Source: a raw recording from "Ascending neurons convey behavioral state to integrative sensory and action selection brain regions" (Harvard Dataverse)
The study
The authors screen Drosophila ascending neurons, which run from the ventral nerve cord to the brain, recording their axons while the tethered fly behaves on a ball, spontaneously or after CO2 puffs.

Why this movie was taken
One of 50 driver lines, each labelling different neurons; lines are not controls for each other. Adult female, SS29621 split-Gal4 driving OpGCaMP6f (cyan, calcium) and tdTomato (red, activity-independent); whitish where both are bright. Top: side camera, fly facing right, scale unknown. Bottom: synchronized two-photon cross-section of the neck connective, about 0.16 µm/pixel horizontally, vertical scale unknown. White outlines and magenta 0 and 1 are drawn axon ROIs and can hide axon; one ROI may hold several fibres. 30 frames/s, 9.97 s; the two-photon image updates only about 4.3 times/s. Fastest steps are barely resolved. No puff is recorded. The panel is a noisy, compressed rendering, not dF/F, so small changes may be invisible; black or warped margins are probably padding or motion correction. Seconds 6-16 of a 150 s video, window picked automatically from fluorescence traces.

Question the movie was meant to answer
What does the fly do, and does fluorescence in the outlined axons change in relation to its behaviour?

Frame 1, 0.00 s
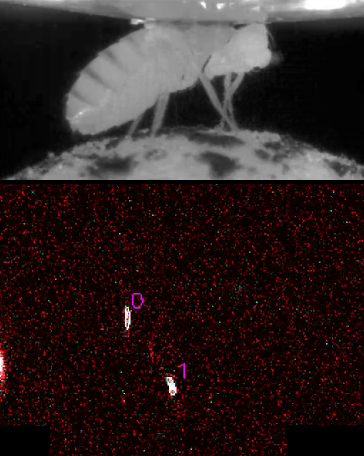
Ascending neurons have cell bodies and dendrites in the ventral nerve cord, the fly's counterpart of a spinal cord, and send axons through the neck connective to the brain. In general they carry news of what the limbs and body are doing, such as walking, resting or grooming, so that the brain can interpret sensation and choose the next action. SS29621 labels a small subset of them. When such an axon fires, calcium enters through voltage-gated channels and OpGCaMP6f brightens. It then fades over some hundreds of milliseconds, so it blurs single spikes and probably individual steps. tdTomato ignores calcium, so a rise in both signals together would suggest tissue movement rather than firing.

In this frame the tethered female has her legs down, with several gathered beneath her head and others bracing behind. She looks to be standing, although one frame cannot separate a pause from mid-stride. The connective is cut across, so each axon appears as a small spot. ROI 1 encloses whitish pixels, but the drawn outlines cover much of both axons, so a resting calcium level cannot be read yet. A bright unoutlined structure at the edge of the section may be another labelled process or autofluorescent tissue. The test is whether OpGCaMP6f in either ROI changes with her behaviour.

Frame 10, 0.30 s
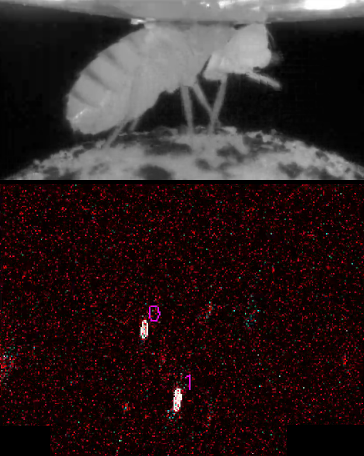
The fly starts walking forward. Within the first 0.1 s a foreleg swings out past her head and plants, and a middle leg swings forward behind it. The ball gives a brief jolt toward her head as that foreleg lifts, then creeps back beneath her, and only from about 0.2 s does it roll back fast, as planted legs push against it and a foreleg lifts again. The opening jolt means that the first frame caught her in mid-adjustment, shifting her weight before stepping, and not fully at rest.

The connective shifts as she sets off. Both axons are displaced by unequal amounts, the bright structure at the edge almost vanishes, and faint new profiles appear. Her effort probably bends the neck tissue and moves it through the focal plane. Some OpGCaMP6f specks now lie beside ROI 1 and in unoutlined profiles, but they arrive with this shift and in a single two-photon update. They may be fibres entering the plane. Inside both outlines OpGCaMP6f is, if anything, slightly lower against tdTomato than in the first frame, so starting to walk has not yet brought a calcium rise.

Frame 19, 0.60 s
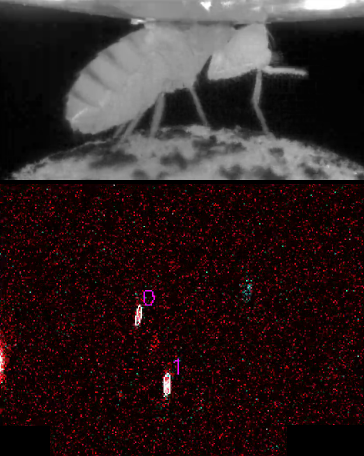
The fly is now in sustained forward walking. Her forelegs take turns: one plants and pulls back while the other reaches out past her head. Foreleg swings come at about 0.30, 0.47 and 0.60 s, so each leg probably steps roughly three times per second. The middle legs sweep rearward in stance, and the ball rolls back beneath her. Local circuits in the nerve cord probably generate this alternation, with feedback from leg sense organs.

The connective provides only one new two-photon sample. Both axons shift again, and the edge structure returns, bright mainly in tdTomato. This strengthens the view that it had left the focal plane. The OpGCaMP6f specks beside ROI 1 are largely gone, so they give no support for lasting activation. Both outlines now show more tdTomato and less overlap with OpGCaMP6f than at the start, so calcium is level or easing down at this early stage of walking. One unoutlined profile keeps its OpGCaMP6f signal with little tdTomato, but its identity and resting level are unknown.

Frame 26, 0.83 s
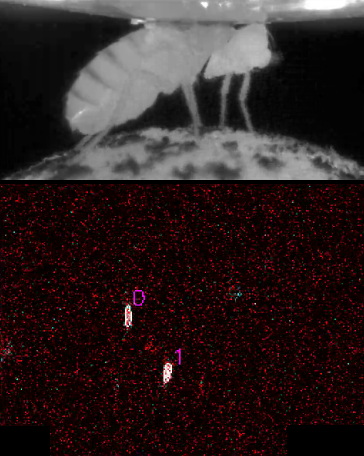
The fly keeps walking forward at the same rhythm. The extended foreleg plants by 0.63 s, a middle leg swings forward beneath her head at 0.67 s, and the next foreleg reaches out at 0.77 s and is down by 0.80 s. This swing fits the earlier spacing of about 0.15 s and supports roughly three steps per second for each foreleg. Planted legs continue to drive the ball backward.

The connective again supplies one new sample, and it has moved: both axons shift in different directions, while the edge structure nearly disappears as it did at walking onset. Its repeated loss and return favours tissue moving through the focal plane, perhaps with body effort, though sampling is too slow to tie this to step phase. ROI 1 holds somewhat more whitish pixels, but outline and displacement make that weak evidence for calcium. ROI 0 shows no clear rise. The unoutlined OpGCaMP6f profile shifts alongside ROI 0 and dims, so its dimming need not mean less activity.

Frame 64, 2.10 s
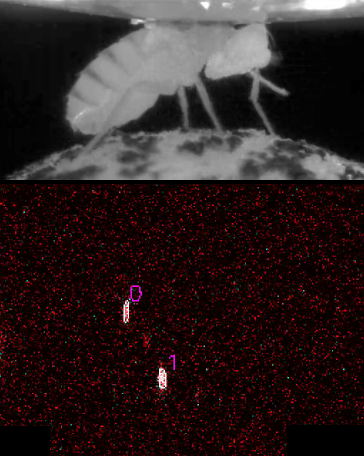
The fly stops advancing and briefly walks backward before setting off again. From 0.93 to 1.03 s the ball still rolls back. Both forelegs then stay planted while the ball first barely moves and then, from about 1.27 to 1.57 s, turns the other way, toward her head, by roughly 0.4 of a body length. Her planted forelegs are carried out in front of her as it goes, and one lifts at 1.43 to 1.47 s. In other flies such forward rotation of the ball marks short episodes of backward walking (PMC6197219), and her planted legs are probably pushing in reverse. By 1.6 s the ball rolls back again, forelegs reach at 1.67 and 2.10 s, and forward stepping has returned. No recorded puff triggers the reversal.

OpGCaMP6f declines against tdTomato in both ROIs across the interval, and both outlines are filled mainly with tdTomato at 1.87 s before partly recovering by 2.10 s. Because the two fall together although they shift differently, a modest drop in calcium is plausible. Backward stepping brings no rise. A few specks beside ROI 1 at 1.03 s do not persist. The unoutlined OpGCaMP6f profile fades until it is essentially gone by 2.10 s, through falling activity or loss from the focal plane.

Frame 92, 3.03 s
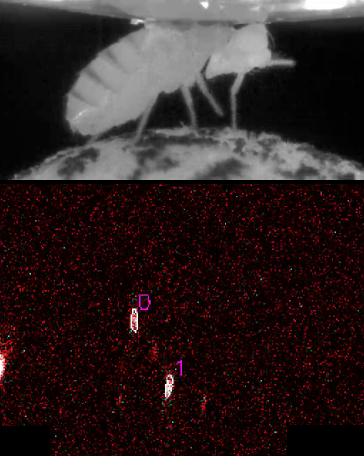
The fly keeps stepping, but her progress comes in bursts. The ball rolls back at about 2.2 to 2.35 s, then nearly stops and drifts slightly toward her head until about 2.67 s, with both forelegs down at 2.57 s. From 2.7 s it rolls back steadily. Foreleg swings still follow one another about every 0.15 s, including separate ones at 2.70, 2.87 and 3.03 s with both feet down in between, so the opposite legs are probably alternating. Several of these swings pass almost level with her head, as others did earlier. This is probably the normal peak of a fast swing, caught or missed by the camera.

Neither ROI shows a lasting OpGCaMP6f rise, and both remain lower against tdTomato than in the first frame. The few specks around ROI 1 at 3.03 s arrive as other faint profiles, mainly tdTomato, come into view. The edge structure glimmers at 2.57 s, is lost at 2.87 s and is bright in both channels at 3.03 s, which again suggests a shift in focal plane. Stepping at this pace, broken by hesitation, therefore does not visibly raise calcium in either axon.

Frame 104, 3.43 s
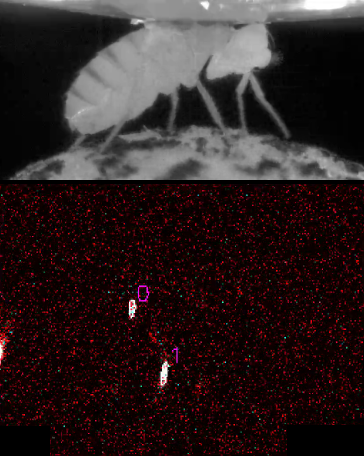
The fly walks forward briskly and then slips into reverse. Until about 3.27 s the ball rolls back beneath her, with a foreleg down by 3.10 s and further swings close behind. From about 3.3 s it turns toward her head and is still doing so at 3.43 s, so she is stepping backward while a foreleg reaches out at 3.40 s and nearly touches the ball at 3.43 s. Foreleg swings stay about 0.13 s apart, nearly four steps per second for each leg if they alternate. The step rhythm thus continues while the direction of thrust reverses, which suggests that the same leg rhythm is being paired with a different stance push.

The connective supplies one new sample, at about 3.27 s, and both ROIs are fuller in OpGCaMP6f: its level against tdTomato rises from about 0.61 to 0.78 in ROI 0 and from 0.76 to 0.88 in ROI 1. Both axons have moved and the outline of ROI 0 is smaller, so one sample cannot settle it. However, the rise occurs in both axons together, and the edge structure stays bright, so a calcium rise is the likelier reading.

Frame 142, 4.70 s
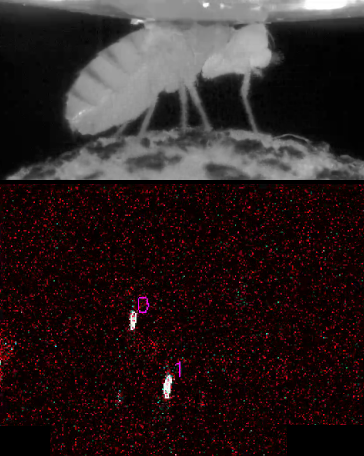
The fly walks vigorously, and both recorded axons now carry a sustained calcium rise. The ball rolls back from about 3.5 to 3.84 s, turns briefly toward her head at 3.87 to 4.03 s, and then rolls back strongly for more than half a second, the longest forward run so far. Foreleg swings vary in height, nearly level with her head at 3.87 s and lower at 4.27 and 4.50 s. At 4.70 s one foreleg is planted and the other is folded beneath her head.

OpGCaMP6f stays high in sample after sample. Against tdTomato it reaches about 0.9 in ROI 0 and above 0.9 in ROI 1, so the overlap of the two reporters fills both outlines. Around ROI 1 OpGCaMP6f also spreads beyond the outline while tdTomato there hardly changes. The rise holds across large and small outlines and large tissue shifts, and it appears in both axons at once. Focal movement alone would be expected to brighten tdTomato too, so increased firing is the better explanation. It continues through the brief reversal, so it follows vigorous stepping more than its direction. An unoutlined OpGCaMP6f profile appears briefly at about 4.2 s and fades.

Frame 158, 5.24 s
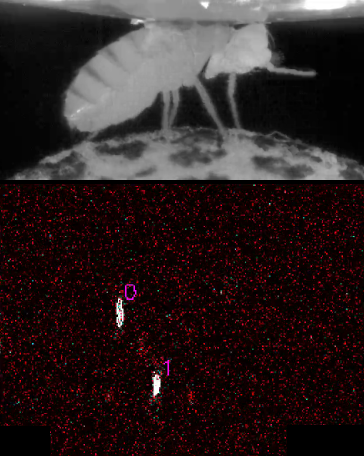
The fly halts for a moment and then makes a strong backward bout. A foreleg swings low at 4.87 s and plants by 4.97 s, and the ball is almost still until about 5.03 s while forelegs and a middle leg bunch beneath her head. The ball then turns fast toward her head until 5.24 s, by nearly half a body length, so her planted legs are driving her backward. The forelegs step during this reversal, one reaching out at 5.14 s and another held nearly level with her head at 5.24 s. The other legs support her and move the ball, so this is backward walking and not grooming. What triggers the switch is not visible.

Both axons keep their raised OpGCaMP6f, at about 0.89 of tdTomato in ROI 0 and 0.96 in ROI 1, through the halt and into the reversal. The halt is too short for OpGCaMP6f to decay far, so steady firing and bridged decay both remain possible. Both axons shift and the edge structure fades, yet ROI 0 and ROI 1 stay bright, which again argues against focus as the source of the rise.

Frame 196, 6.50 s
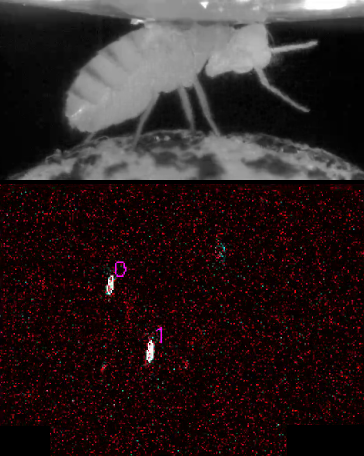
The fly makes her fastest forward run, backs up briefly, then stops and frees both forelegs. From about 5.3 to 5.84 s the ball rolls back faster than at any earlier time. From 5.9 to 6.07 s it turns toward her head, and then it stays nearly still. By 6.07 s both forelegs are off the ball. At 6.14 to 6.17 s they are drawn up together against her face, they rise together in front of it by 6.37 s, and from 6.4 s they part, one high and one low, while the middle and hind legs brace. Grooming flies move the forelegs together in head sweeps and oppositely in rubbing (PMC8694699), so she has probably switched from walking to cleaning her head, although the feet are not resolved touching it.

OpGCaMP6f peaks in both ROIs during the fast run, nearly equal to tdTomato at 5.84 s. It begins to fall once she stops: by 6.30 s to about 0.77 in ROI 0 and 0.90 in ROI 1. Calcium thus outlasts the walking only briefly and is not sustained by foreleg movement. An unoutlined OpGCaMP6f profile with little tdTomato appears by 6.30 s. It could be a fibre activated by the foreleg movement, but both axons have shifted, and 6.30 and 6.50 s share one two-photon sample.

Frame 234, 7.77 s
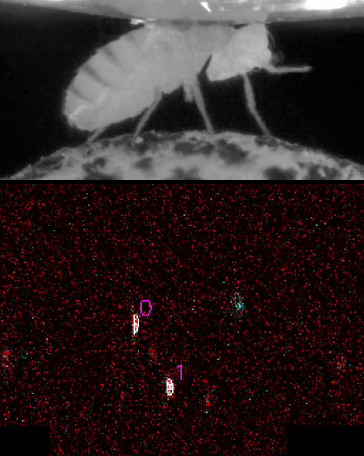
The fly grooms for most of this interval, and calcium in both recorded axons drains away as she does so. From 6.50 to about 7.37 s the ball stays almost still while both forelegs work in front of her head, closing together at 6.54, 6.84, 6.94, 7.04, 7.17 and 7.34 s and parting in between. Closures about 0.1 to 0.17 s apart fit foreleg rubbing, which in other flies cycles at 5 to 7 per second (PMC8694699), although contact is not resolved. A foreleg reaches down at 7.4 s. The ball first turns toward her head, so she backs up for about 0.2 s, and then begins to roll back from about 7.7 s.

OpGCaMP6f falls against tdTomato from about 0.70 to 0.57 in ROI 0, while ROI 1 stays at 0.70 to 0.80, well below its walking level. The axons stay nearly in place during rubbing, so this decline is not explained by their shifting, and they jump together as walking resumes. The first steps bring no rebound yet. The unoutlined OpGCaMP6f profile persists and is fuller at 7.5 to 7.7 s. Its persistence into walking argues against activity specific to rubbing.

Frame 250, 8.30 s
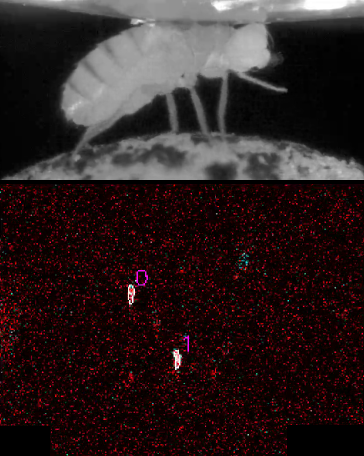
The fly's renewed walking breaks off briefly, then restarts. A middle leg swings forward at 7.87 s and plants by 7.94 s as the ball rolls back. The ball then stays almost still until about 8.20 s while one foreleg remains airborne, reaching far forward at 8.04 s, dropping by 8.14 s without clearly planting and rising again by 8.30 s. With the other legs bracing, this looks like reaching or searching for footing rather than repeated rubbing. By 8.30 s the planted legs have swept rearward with the ball, so stance drive has returned.

The connective gives two new samples, and both axons shift in each. ROI 1 looks fuller again at 8.30 s, with whitish pixels at its outline, while ROI 0 still shows tdTomato inside. The unoutlined OpGCaMP6f profile weakens but persists, which could reflect falling calcium. However, the edge structure brightens and fades again, and a neighbouring tdTomato profile appears only in the first sample, so focal movement could equally explain these changes.

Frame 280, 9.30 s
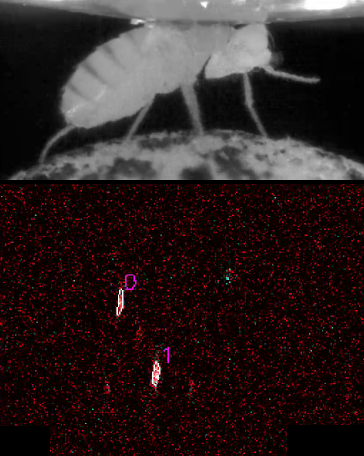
The fly steps in fits and starts, backing up once, and calcium in both recorded axons is low. From about 8.44 to 8.67 s the ball turns toward her head, so she steps backward while a foreleg plants far forward and the other rises to about head level. A short forward push follows and the ball then almost stops. Both forelegs are off the ball together only at about 8.97 s, with middle and hind legs bracing. This double lift is too short to show rubbing and may be a failed switch toward grooming or a search for footing. Both are down by 9.14 s, the ball creeps back, and by 9.30 s one reaches out again while a hind leg trails far behind.

OpGCaMP6f reaches its lowest level in both ROIs, down to about 0.41 of tdTomato in ROI 0 and 0.60 in ROI 1. Slow, broken stepping thus comes with low calcium, whereas the fast bouts before grooming came with high calcium, so these axons seem to follow how vigorously she moves and not simply whether she steps. The unoutlined OpGCaMP6f profile shrinks to a few specks, perhaps as activity falls. Both axons shift and the edge structure vanishes, so changing focus could also explain that profile.

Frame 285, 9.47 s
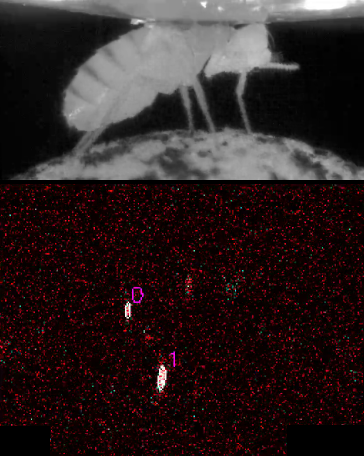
The fly moves back into coordinated stepping, with swings passing between leg pairs. The trailing hind leg leaves its rear position at 9.34 s and is set farther forward by 9.37 s, as the extended foreleg plants. A middle leg swings under the thorax at 9.40 s and is nearly down by 9.44 s, and the opposite foreleg lifts forward at 9.47 s. The ball hardly turns until the foreleg is down, then rolls back, so propulsion resumes once stance legs load it. The foreleg swings are about 0.17 s apart, close to the earlier rhythm, which suggests the nerve cord's stepping circuits have recovered quickly.

The connective supplies one sample, new by 9.34 s and unchanged through these steps, so it cannot show a response to them. Both ROIs are fuller in OpGCaMP6f than at 9.30 s, ROI 0 rising from about 0.46 to 0.72 of tdTomato and ROI 1 from 0.60 to 0.78. A shared, modest calcium rise as stepping picks up would fit the earlier link with vigorous movement. However, both axons shift, a tdTomato profile appears elsewhere and the unoutlined OpGCaMP6f profile becomes diffuse, so a single sample cannot exclude focal change.

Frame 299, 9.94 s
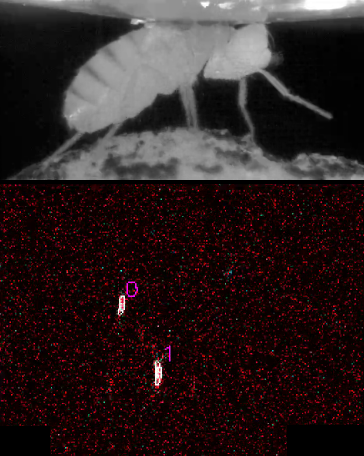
The fly steps, backs up briefly, then drives forward until her leading foreleg reaches into a gap in her footing. The lifted foreleg drops by 9.54 s and another swing peaks near 9.6 s, while a middle leg swings and a hind leg trails far behind before being drawn forward by 9.70 s. From about 9.60 to 9.74 s the ball turns toward her head, one more short backward episode. It then rolls back fast, bringing a hollow in its surface toward her. A foreleg is raised in front of her head at 9.88 to 9.91 s and at 9.94 s stretches over the hollow without visible contact. Her leg circuits are probably extending a swing that has not yet found load. Uneven ground might also explain some earlier searching reaches, but this is a guess.

The connective gives two new samples, in which both axons shift largely together. OpGCaMP6f in both ROIs sits at an intermediate level, above the low reached during slow stepping and below that of the fast walking bouts. The unoutlined profile shrinks to specks while tdTomato profiles also come and go. Across this excerpt both axons brighten together during the most vigorous walking, forward and backward, and dim during grooming and slow stepping.

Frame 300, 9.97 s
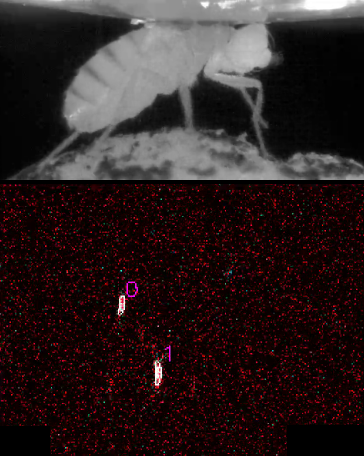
The fly ends her long reach across the hollow within a single video frame, about 33 ms. No foreleg now stretches ahead of her head. One foreleg is sharply flexed, its upper segment nearly level beneath her head, and the lower segments of the two forelegs cross. One foot meets the ball at the near edge of the hollow and the other hangs clear of it. Because the legs overlap, it is unclear whether the reaching leg landed short as its partner lifted, or was simply pulled back. Either fits a swing ended by flexor muscles, perhaps after the foot met no load, with the middle and hind legs bracing. The ball rolls back only slightly.

The connective image is unchanged, so it probably repeats the last sample and cannot show a response to this step. The overall reading stands: OpGCaMP6f in both ROIs was highest during the fast forward and backward walking before grooming and lower during grooming and hesitant stepping. One long bout cannot show whether these axons report speed, effort or some other aspect of walking, and signals tied to single steps would be missed.

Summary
Ascending neurons carry information about limb and body actions from the nerve cord to the brain. When they fire, calcium enters the axon and OpGCaMP6f brightens, while tdTomato does not respond. The fly walks forward from the first fraction of a second, each foreleg stepping roughly three times per second, but she repeatedly reverses: the ball turns toward her head, so she steps backward, at about 1.27-1.57, 3.3-3.47, 3.87-4.03, 5.04-5.24, 5.9-6.07, 7.47-7.7, 8.44-8.67 and 9.6-9.74 s. Her forward runs are fastest at 4.07-4.64 and 5.3-5.84 s. By 6.07 s both forelegs leave the ball. They fold up together against her face and then close and part until 7.37 s, probably head sweeping and rubbing, although contact is unresolved. Stepping afterwards is slower and broken, and she ends reaching over a hollow in the ball (9.94 s). OpGCaMP6f in both axons eases down until about 3 s, is high from about 3.3 to 6.1 s, and falls through grooming. Both axons also shift repeatedly, so the tissue moves through the focal plane.

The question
The movie answers this in part. Both ROIs change together, and in relation to behaviour. Inside the outlines, displayed OpGCaMP6f against tdTomato averages about 0.61 (ROI 0) and 0.74 (ROI 1) at 1.3-3.1 s, 0.88 and 0.94 at 3.2-6.2 s, and 0.53 and 0.69 at 7.4-9.2 s. The rise is present at every outline size, tdTomato around the axons stays level, and the ratio does not follow axon position, so outline or focus is an unlikely cause. It follows how fast the ball turns in either direction over the preceding half second (correlation about 0.8) better than forward motion alone (about 0.4). The likeliest reading is that both axons fire more during vigorous walking and less during grooming or slow stepping. This rests on one long bout, the outlines hide much of each axon, and sideways turning was not measured. Single steps are not resolved. Measured ratios over all 150 s would be needed to confirm it.

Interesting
1. The two ROIs rise and fall almost as one (correlation about 0.87). In moonwalker ascending neurons the left and right axons are also strongly correlated (PMC6197219), so these may be a left-right pair, which is a guess. They stay high through both forward and backward bouts, so they may report effort or speed more than direction. Confidence is moderate. Comparing matched forward and backward bouts would test this.

2. An unoutlined profile with OpGCaMP6f but little tdTomato shows early (about 0.5 s), is absent at 2.10 s, returns by 6.30 s, is fullest near 7.5 s and is weak by 9.97 s. During grooming it is brighter while the ROIs fall. It could be another fibre with opposite tuning, or one moving through focus. Confidence is low. Volumetric imaging with its own ROI over many bouts would test this.

3. The axons stay nearly still during probable rubbing (6.54-7.24 s) and jump when walking resumes. Walking effort, or the change of posture between the two, may strain the neck more than foreleg movement does. It is one bout, so confidence is moderate. Faster tdTomato imaging aligned to ball speed and tracked legs would test it.

